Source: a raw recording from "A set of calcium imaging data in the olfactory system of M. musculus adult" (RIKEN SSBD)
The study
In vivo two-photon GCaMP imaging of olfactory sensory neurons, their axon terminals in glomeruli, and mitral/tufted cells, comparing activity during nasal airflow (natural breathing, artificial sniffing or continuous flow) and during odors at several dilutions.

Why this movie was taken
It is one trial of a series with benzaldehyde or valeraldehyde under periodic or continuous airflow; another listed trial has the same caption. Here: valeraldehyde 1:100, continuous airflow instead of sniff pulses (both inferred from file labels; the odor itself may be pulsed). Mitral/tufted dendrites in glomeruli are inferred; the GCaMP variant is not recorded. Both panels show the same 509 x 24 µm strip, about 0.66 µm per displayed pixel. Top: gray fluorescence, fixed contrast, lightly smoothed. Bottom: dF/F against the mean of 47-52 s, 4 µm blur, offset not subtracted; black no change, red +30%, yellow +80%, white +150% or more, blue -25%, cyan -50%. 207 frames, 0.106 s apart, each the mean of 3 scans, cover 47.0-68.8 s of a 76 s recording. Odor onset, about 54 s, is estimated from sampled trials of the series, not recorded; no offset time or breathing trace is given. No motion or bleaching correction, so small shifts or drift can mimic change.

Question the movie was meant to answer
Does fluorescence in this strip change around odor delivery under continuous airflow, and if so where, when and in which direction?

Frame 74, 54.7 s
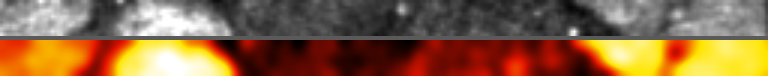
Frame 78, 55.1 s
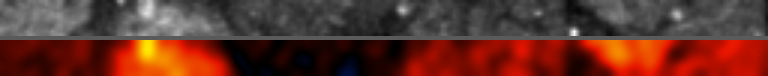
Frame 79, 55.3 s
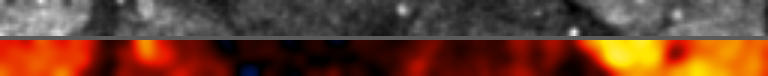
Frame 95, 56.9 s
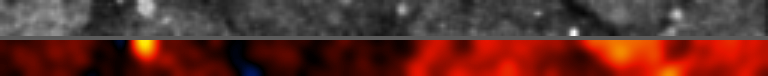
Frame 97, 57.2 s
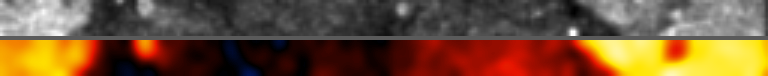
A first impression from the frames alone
A structure unseen at rest builds up on the second burst while its own glomerulus weakens, and stays raised for seconds after the odor. Frames: the spot is not distinguishable before the odor or at 54.7 s, stands out by 55.0 s and exceeds the surrounding neuropil at 55.7 s. The notes give >150% on the second burst, when the neuropil reaches only about 90%, then a decline over many cycles. A weak positive patch stays there at 61.3-63.7 s while nearby tissue is near or below rest. Inference: it may be the soma or thick dendrite of a juxtaglomerular cell that integrates successive bursts. If it is inhibitory, its build-up would coincide with the weakening and delay of its glomerulus, making it a candidate cause. Slow calcium clearance in a large compartment is the simpler explanation.

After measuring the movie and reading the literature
One cell joins in late and stays on
Inside one smell-processing unit of a mouse's brain, one cell body brightened late, over successive odor puffs, in 4 of 6 trials while its surroundings weakened or held steady, then faded over seconds; in an identical repeat it hardly responded.

Limits first. This is one cell in six trials, its first-burst signal is clipped, its true input was not recorded, and in the main movie alone slow calcium integration is a sufficient explanation (R2 0.97).

The bright spot is most likely a cell body, about 11 µm wide, at the rim of the rounded glomerulus and cut by the strip edge. It is faintly visible at rest. In 5 of 6 trials a thin curved patch inside the glomerulus follows it more closely than any of 300 random patches there, which suggests a process entering this glomerulus.

The first account needs two corrections. The cell already brightens during the first burst, a frame after its surroundings, and both then reach the display ceiling. And persistence after this odor is small, a few units decaying in about a second. The growth is nevertheless real: in unclipped frames its excess goes from 11-15 before the second burst to 33-38 after it with all four background masks, while the glomerulus falls. Shifts within this trial are at most half a pixel.

Across trials, late build-up during odor appears in 4 of 6. In two benzaldehyde trials the cell adds little for three cycles, when the glomerulus is strongest, then climbs to 60 or more as the glomerulus weakens. A leaky integral at the measured decay, passed through any monotone curve, fails there under every mask, although the same test recovers a synthetic case. In the identical repeat of the main trial the first-cycle drive is nearly the same, but excess after burst 2 is only 4-12 against 33-44. With periodic valeraldehyde the cell steps up on cycle three, but slow integration also fits. Delayed recruitment by something the glomerular average does not show is therefore my inference, at about 0.7; its mechanism is untested.

The idea that this cell weakens its glomerulus is not supported for the early drop, which is larger in the repeat where the cell barely responds. Post-odor undershoot beside a lingering cell in three trials leaves a slower inhibitory role open, though a fourth trial undershoots without the cell. Sensory adaptation is a plausible, untested alternative. Cell class is unknown.

The cell joined during odor in all four trials with low resting glomerular signal and neither of two with high: a hint, seen afterward.

The source paper could not be read. The nearest opened paper, PMC4219419, already reports slowly rising glomerular-layer and mitral responses. What remains is the cycle-by-cycle comparison of one soma with its own tuft, with near-failure on an identical trial: a new case of a known kind.

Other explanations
(a) Slow clearance/leaky integration of tuft-like input. FOR: sufficient in 124 (0.97) and 127 (0.92); improves with unphysically long tau elsewhere. AGAINST: 120, 121 and the 124/125 pair. It surely shapes the tail; as sole cause in all trials 0.2.
(b) Inhibitory cell that weakens its glomerulus. AGAINST: cycle-2/cycle-1 ring peak is 0.37 in 125 with weak soma versus 0.56 in 124 (first peaks partly clipped in both); in 127 ring stays 22-26 while the soma climbs; in 123 the tuft falls below rest without the soma. FOR: the tuft undershoots after odor where the soma lingers in 120, 121 and 127 (-6.9, -9.6, -3.6), less in 124 and 125 (-0.3, -1.5), and from cycle 2 to 10 the tuft falls more in 124 (0.45), 120 (0.39) and 121 (0.41) than in 125 (0.83), though 127 (0.80) with the strongest soma does not. Main cause of early weakening 0.05; some slow inhibitory contribution not excluded.
(c) Sensory adaptation weakens the tuft independently of the soma: about 0.6, untested.
(d) Clipping or neuropil bleed-through: explains much of the first-burst look; as the full account 0.03.
(e) Shift or focus: lateral excursions about 1 px or less; slow focus change not directly measured, and puncta in 123 are dimmer; 0.04.
(f) GCaMP supralinearity: any monotone transform was allowed and still failed in 120 and 121; contributor, sole cause 0.05.
(g) The cell receives late excitation that the tuft average does not show (network facilitation): fits all trials, untested; this is a form of the preferred reading.

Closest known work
Nearest opened: PMC4219419 (Adam et al. 2014). Same: under 15 s odor, many glomerular-layer interneurons and mitral cells rise slowly, keep rising, decay slowly, and more cells are recruited, while tufted cells mostly peak within 3 s and adapt. This also speaks against a tufted identity for our cell. Left as new, in passages read: one soma against its own tuft, cycle by cycle, with near-failure on an identical trial.
PMC8059884 (opened): facilitating, adapting and prolonged glomerular glutamate signals over repeated inhalations, external tufted cells suggested as a source. Differs: neuropil, not one soma.
PMC6597857 (opened): sister superficial tufted somata differ in timing from each other and are compared with glomerular signal. Differs: single inhalations at 0.25 Hz.
PMC5890244 (opened): diverse sister mitral/tufted responses; first sniff only.
PMC3578271 (opened): juxtaglomerular neurons clustered at their glomerulus, ON and OFF responses.
Not opened: Matsumoto 2009 (persistent mitral discharge) and Patterson 2013 (odor afterimage), seen as references; PMC6397951.

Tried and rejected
Linear slow filter of ring signal, fitted per trial: R2 0.90-0.94 in 124, 125 and 127, 0.83 in 123, 0.69 in 120, 0.67 in 121, with inconsistent gains (0.05-0.35) and time constants. These include a direct neuropil term, so high values in part reflect bleed-through.
Deconvolution (tau 0.5, 1.0, 1.6 s): in 124 soma input per unit tuft signal rises from 0.14-0.16 in cycle 1 to 0.37-0.82 in cycle 3, but absolute input in cycle 2 is not clearly above cycle 1 (34/35, 31/25, 30/21), and cycle 3 is not above cycle 1 at tau 1.6 s (27 vs 30). 'More input on burst 2' is therefore not shown in the main movie.
Leaky-integral model with raw rather than baseline-subtracted tuft signal: fits similar or worse, pooled R2 0.01-0.08. Baseline-subtracted pooled R2 0.13-0.51 over tau 1-3 s. R2 in 125 is uninformative (little signal).
Other late risers: a disc at x about 343 in 120 and 121 and a patch at x about 668 in 124, 125 and 127 also build up, so this cell is not unique; their neighbor subtraction was crude. x about 570 was erratic and not interpreted.
Artefact of processing: light smoothing and three-scan averaging spread signal by a pixel or a frame, too little to make growth over several cycles. Single-plane imaging of a 24 µm strip crops the soma and could mix out-of-plane processes; four masks agree, but this is not removed.

